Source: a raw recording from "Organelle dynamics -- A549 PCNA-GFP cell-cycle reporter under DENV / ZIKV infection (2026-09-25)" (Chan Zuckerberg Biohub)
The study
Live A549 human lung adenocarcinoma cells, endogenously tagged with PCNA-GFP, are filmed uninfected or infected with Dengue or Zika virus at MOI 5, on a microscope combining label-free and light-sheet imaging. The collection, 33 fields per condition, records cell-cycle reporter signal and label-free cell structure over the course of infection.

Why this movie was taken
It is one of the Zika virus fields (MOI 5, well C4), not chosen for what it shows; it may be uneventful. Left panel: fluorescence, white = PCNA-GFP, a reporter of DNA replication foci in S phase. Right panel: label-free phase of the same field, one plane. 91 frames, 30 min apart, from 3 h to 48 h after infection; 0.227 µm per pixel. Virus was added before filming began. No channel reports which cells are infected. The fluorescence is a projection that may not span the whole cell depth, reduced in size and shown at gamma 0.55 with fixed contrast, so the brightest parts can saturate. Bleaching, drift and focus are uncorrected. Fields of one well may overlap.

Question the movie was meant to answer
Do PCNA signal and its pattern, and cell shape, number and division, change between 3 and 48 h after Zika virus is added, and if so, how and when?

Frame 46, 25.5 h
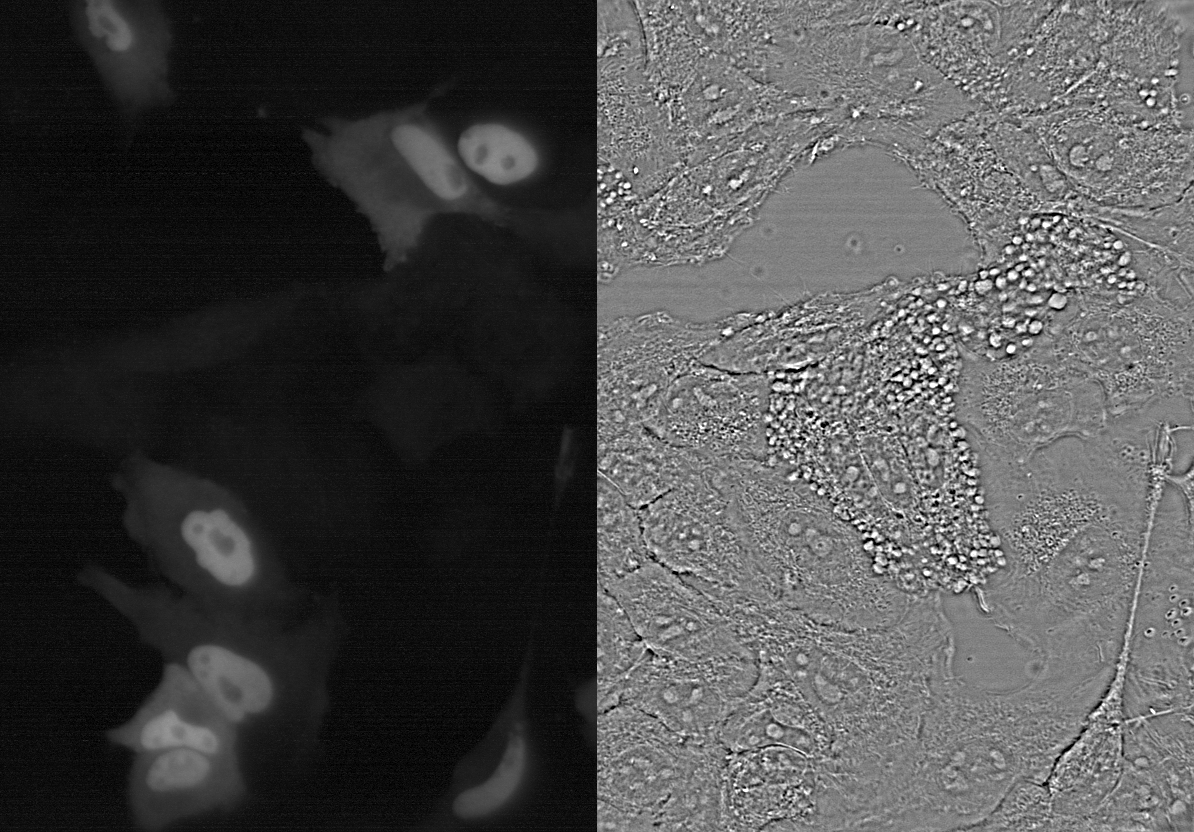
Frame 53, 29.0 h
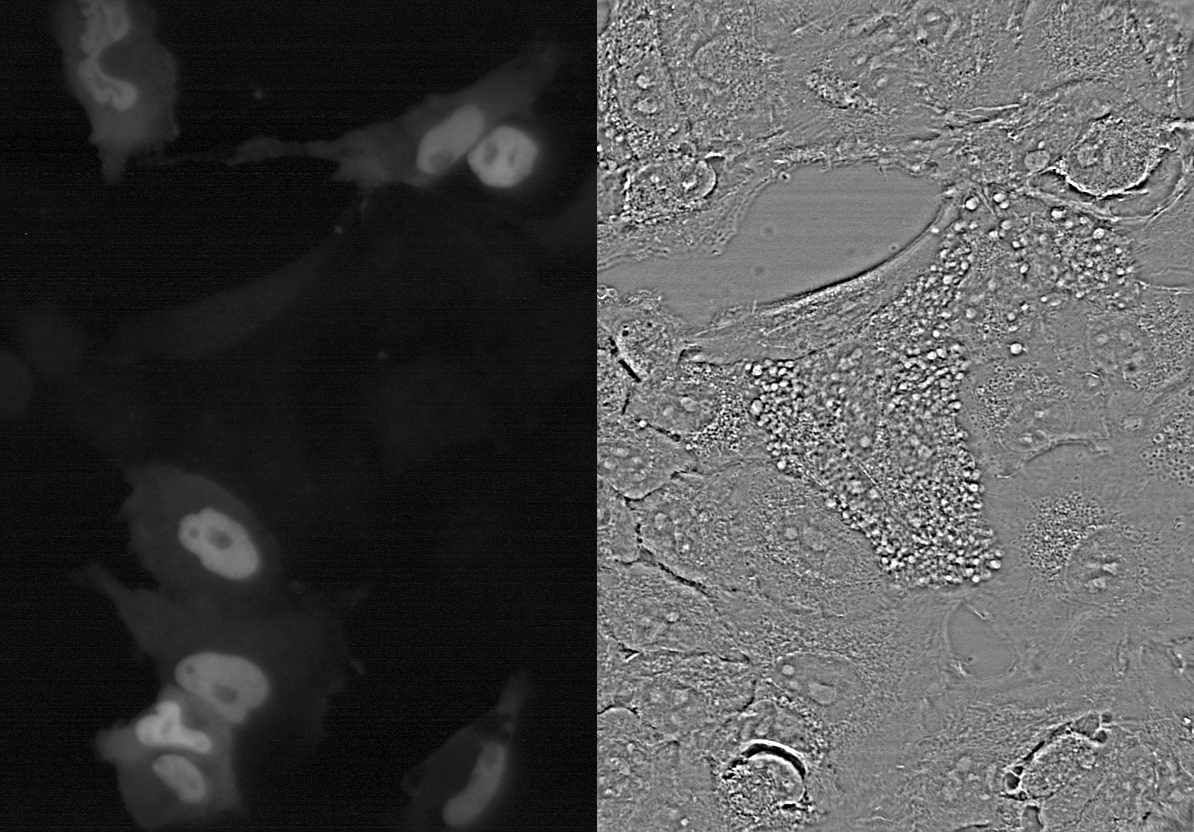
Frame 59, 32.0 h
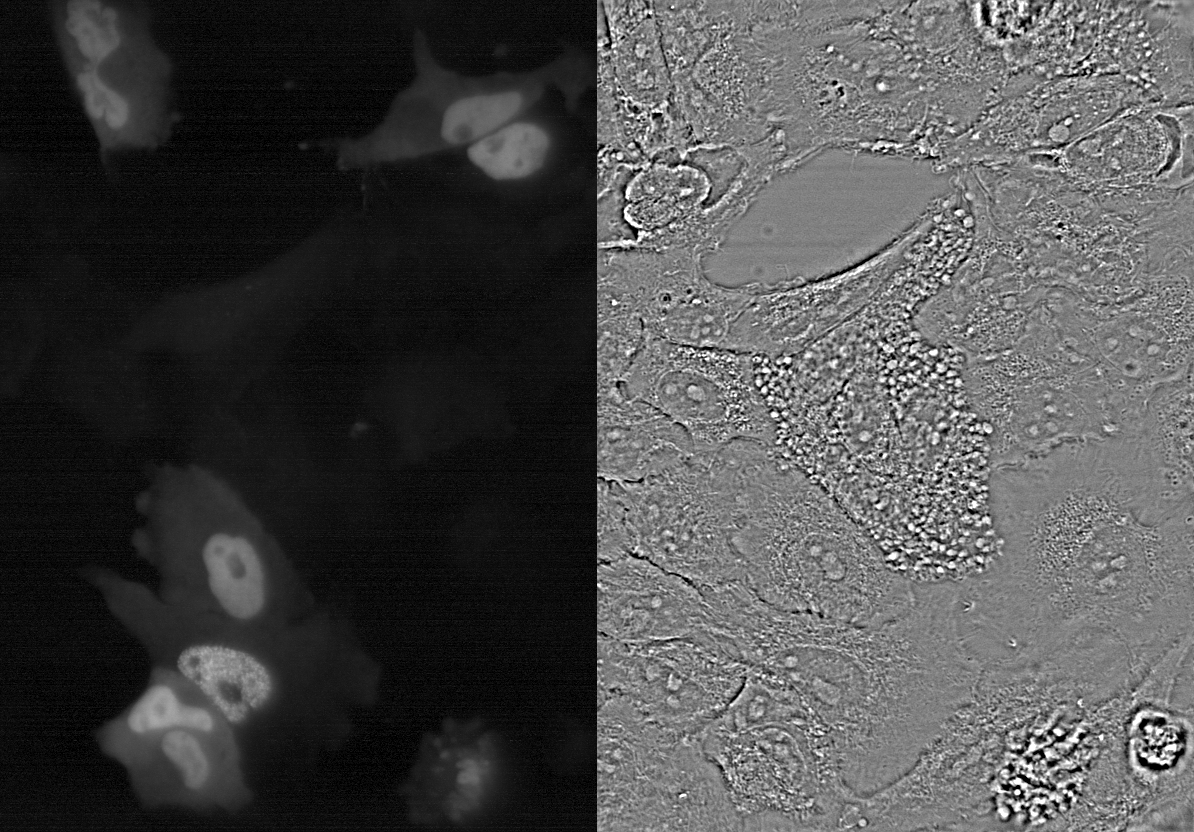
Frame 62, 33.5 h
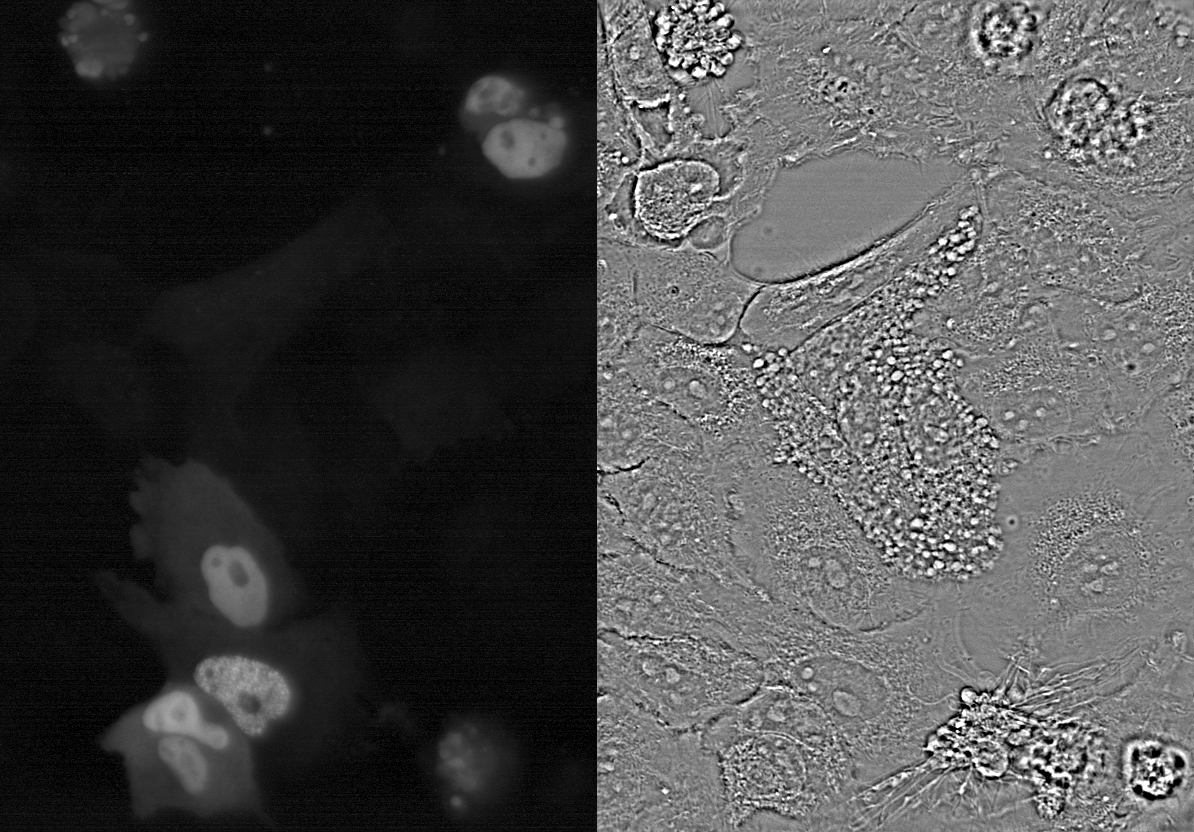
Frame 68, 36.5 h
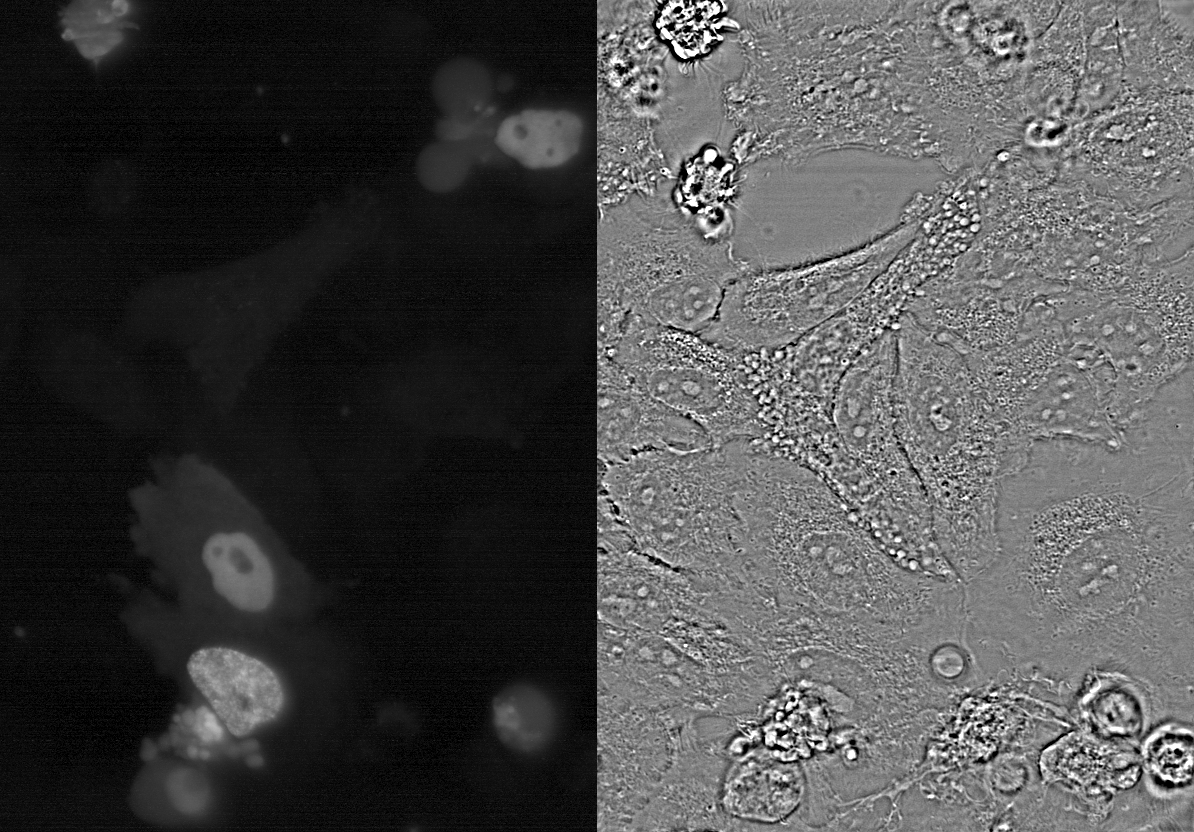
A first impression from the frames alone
Nuclei become lobed, C-shaped or crescent-shaped hours before their cells die. Seen: the upper sister's nucleus becomes three-armed from about 25.5 h, the top-edge cell's becomes deeply curved by 27 to 29 h, and the edge daughter's bends into a crescent by 24.5 h. All three cells collapse between 31.5 and 36.5 h. The two labelled survivors keep rounded nuclei for nearly the whole movie. Known: flaviviruses build perinuclear replication compartments on the ER. Inference: PCNA-GFP may act as a negative image of a viral factory pressing on the nucleus, giving a label-free-compatible early predictor of infection and death. Crowding or contraction are alternatives; the edge daughter was also under stretch.

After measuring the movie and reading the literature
Bent nuclei precede some Zika-field deaths, not all
In one Zika-infected field three cells carried bent or notched nuclei for hours before they died, but about as many labelled cells there died with smooth nuclei, and bent nuclei also occur in uninfected and surviving cells, so the shape does not predict death; one of the three nuclei curled around a round body whose identity is untested.

The predictor claim fails the tests that could be run, and the viral mechanism could not be tested, since nothing here stains virus or ER.

The shapes are real. Three of three named cells had distorted nuclei before dying. The upper sister is notched by 23.5 h, three-armed by about 27 h and fragmented at 36.5 h. The top-edge cell is curved by 24.5 h and collapses at 33.5 h. The edge daughter is a crescent by 24.5 h, partly relaxes, and is fragmented by 31.5 h. Separate masks have solidity 0.83-0.91, against 0.96-0.98 in one survivor and mostly 0.95-0.98 in the other.

Yet only 3 of about 6 labelled deaths in this field followed lobing. The lower sister, an elongated upper-right cell and, by inferred identity, its neighbour died with unlobed nuclei (overview sheets). In Zika field 0330 a nucleus bent at 13 h, with solidity 0.71-0.76 and hollows up to 5.6 um deep around 27-29 h, is intact at 48 h. In uninfected field 0011 notched, triangular or C-shaped daughter nuclei occur without death, and some round up and replicate. Both refuting conditions the first reader named are thus met, though control distortion is usually milder.

One named cell supports the proposed cause by eye. In the top-edge cell a round, granular, dim body about 14 um wide lies between what look like two nuclei. One cell in 0257 and one in 0232 show similar bodies before fragmenting; none of six control nuclei examined closely did. Two automated tests did not establish GFP depletion: ratios were near or above 1 in most Zika cells and overlapped controls, and ray troughs were no larger than in controls. The upper sister shows no clear body and is wedged between neighbours; the edge daughter was stretched thin.

Size and place resemble known Zika compartments: asymmetric replication vesicles at the centrosome in A549 cells (PMC13288479), perinuclear ER clusters of 50-300 um2 (PMC10754076) and a toroid (PMC13517270). What would be new is live nuclear moulding up to death; my limited search did not find it, and this movie does not prove it.

Projection could turn a tilted, folded or overlapping nucleus into a bent outline, merge two nuclei, or make thin cytoplasm look like a dim body; gamma exaggerates dim edges. Persistence over hours and matching nuclear outlines in phase in some frames argue against this for the outlines, not for the body. All Zika fields are one well.

Verdict: shapes confirmed in three cells; prediction not supported; factory moulding plausible in one of them, untested.

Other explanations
1. Ordinary post-mitotic or migratory A549 nuclear shape (about 45% as a contributor). For: control 0011 has notched, C-shaped and triangular nuclei after division (solidity about 0.87-0.94) without death. Against: cleanly outlined control concavities were 0.7-2.9 um deep, against 3.8-5.5 um in the top-edge cell; but one control mask gave 4.3 um and solidity 0.79 (0011 frame 75, outline including a touching nucleus), and the top-edge mask also joins two nuclei, so this contrast is weak.
2. Squeeze or stretch: likeliest for the upper sister (about 60%), wedged between its sister and survivor 2 with no clear body in its notches, and for the edge daughter (about 55%), whose nucleus partly re-rounds.
3. Pre-existing binucleate or lobed nuclei (about 40%): top-edge cell; the 0257 cell, bilobed at frames 16-34 before mitosis; the 0330 cell, bent at frame 21. The 0330 cell is as distorted as the top-edge cell (solidity 0.71-0.76, depth 2.6-5.6 um at frames 49-53) yet its nucleus is intact at 48 h.
4. Golgi/centrosome region, vacuole, or an overlying or engulfed neighbour instead of a viral factory (about 30%); in 0257 a dying fragment overlaps the cell.
5. Artefact: see projection note in the report. Rejected for the outlines, open for the body.

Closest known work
Nearest opened: PMC13288479 (matched passages). WNV and ZIKV replication vesicles cluster asymmetrically on one side of the nucleus at the MTOC in A549 cells; ZIKV seen by 30 h. Same: cell line, virus, site, time. Differs: fixed and stained; my word search returned no nuclear-shape result.
PMC10754076 (opened, matched passages): live ER imaging, ZIKV ER clusters merge into perinuclear compartments of 50-300 um2; a 14 um disc is about 150 um2. No nuclear indentation in passages seen.
PMC13517270 (opened, matched passages): ZIKV compartment is a toroid beside the nucleus; NS3 alone makes a similar body.
PMC10766649 (opened, matched passages): flavivirus replication needs SUN2; no nuclear-shape passage matched.
Abstracts only: PMC8699624, toroidal ZIKV viroplasm organised by microtubules; PMC5915449, growing perinuclear ZIKV factory.
From memory, not opened: Cortese et al. 2017 (cited within) and Monel et al. 2017; leads only.
Left as possibly new: following nuclear shape live up to death. It is undemonstrated as a viral effect.

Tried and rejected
- First segmenter: broken by S-phase foci and touching sisters; counts discarded.
- Second segmenter: solidity below 0.90 in 24 of 419 control and 95 of 727 Zika masks. Galleries show merged pairs, foci failures, dead fragments and mitotic cells in both, so it is not an effect size.
- Concavity ratio and ray profiles: failed to establish the depleted body, and did not reliably outline bodies visible by eye, so they are not a refutation either.
- Dengue field and third control not opened (five-movie limit).

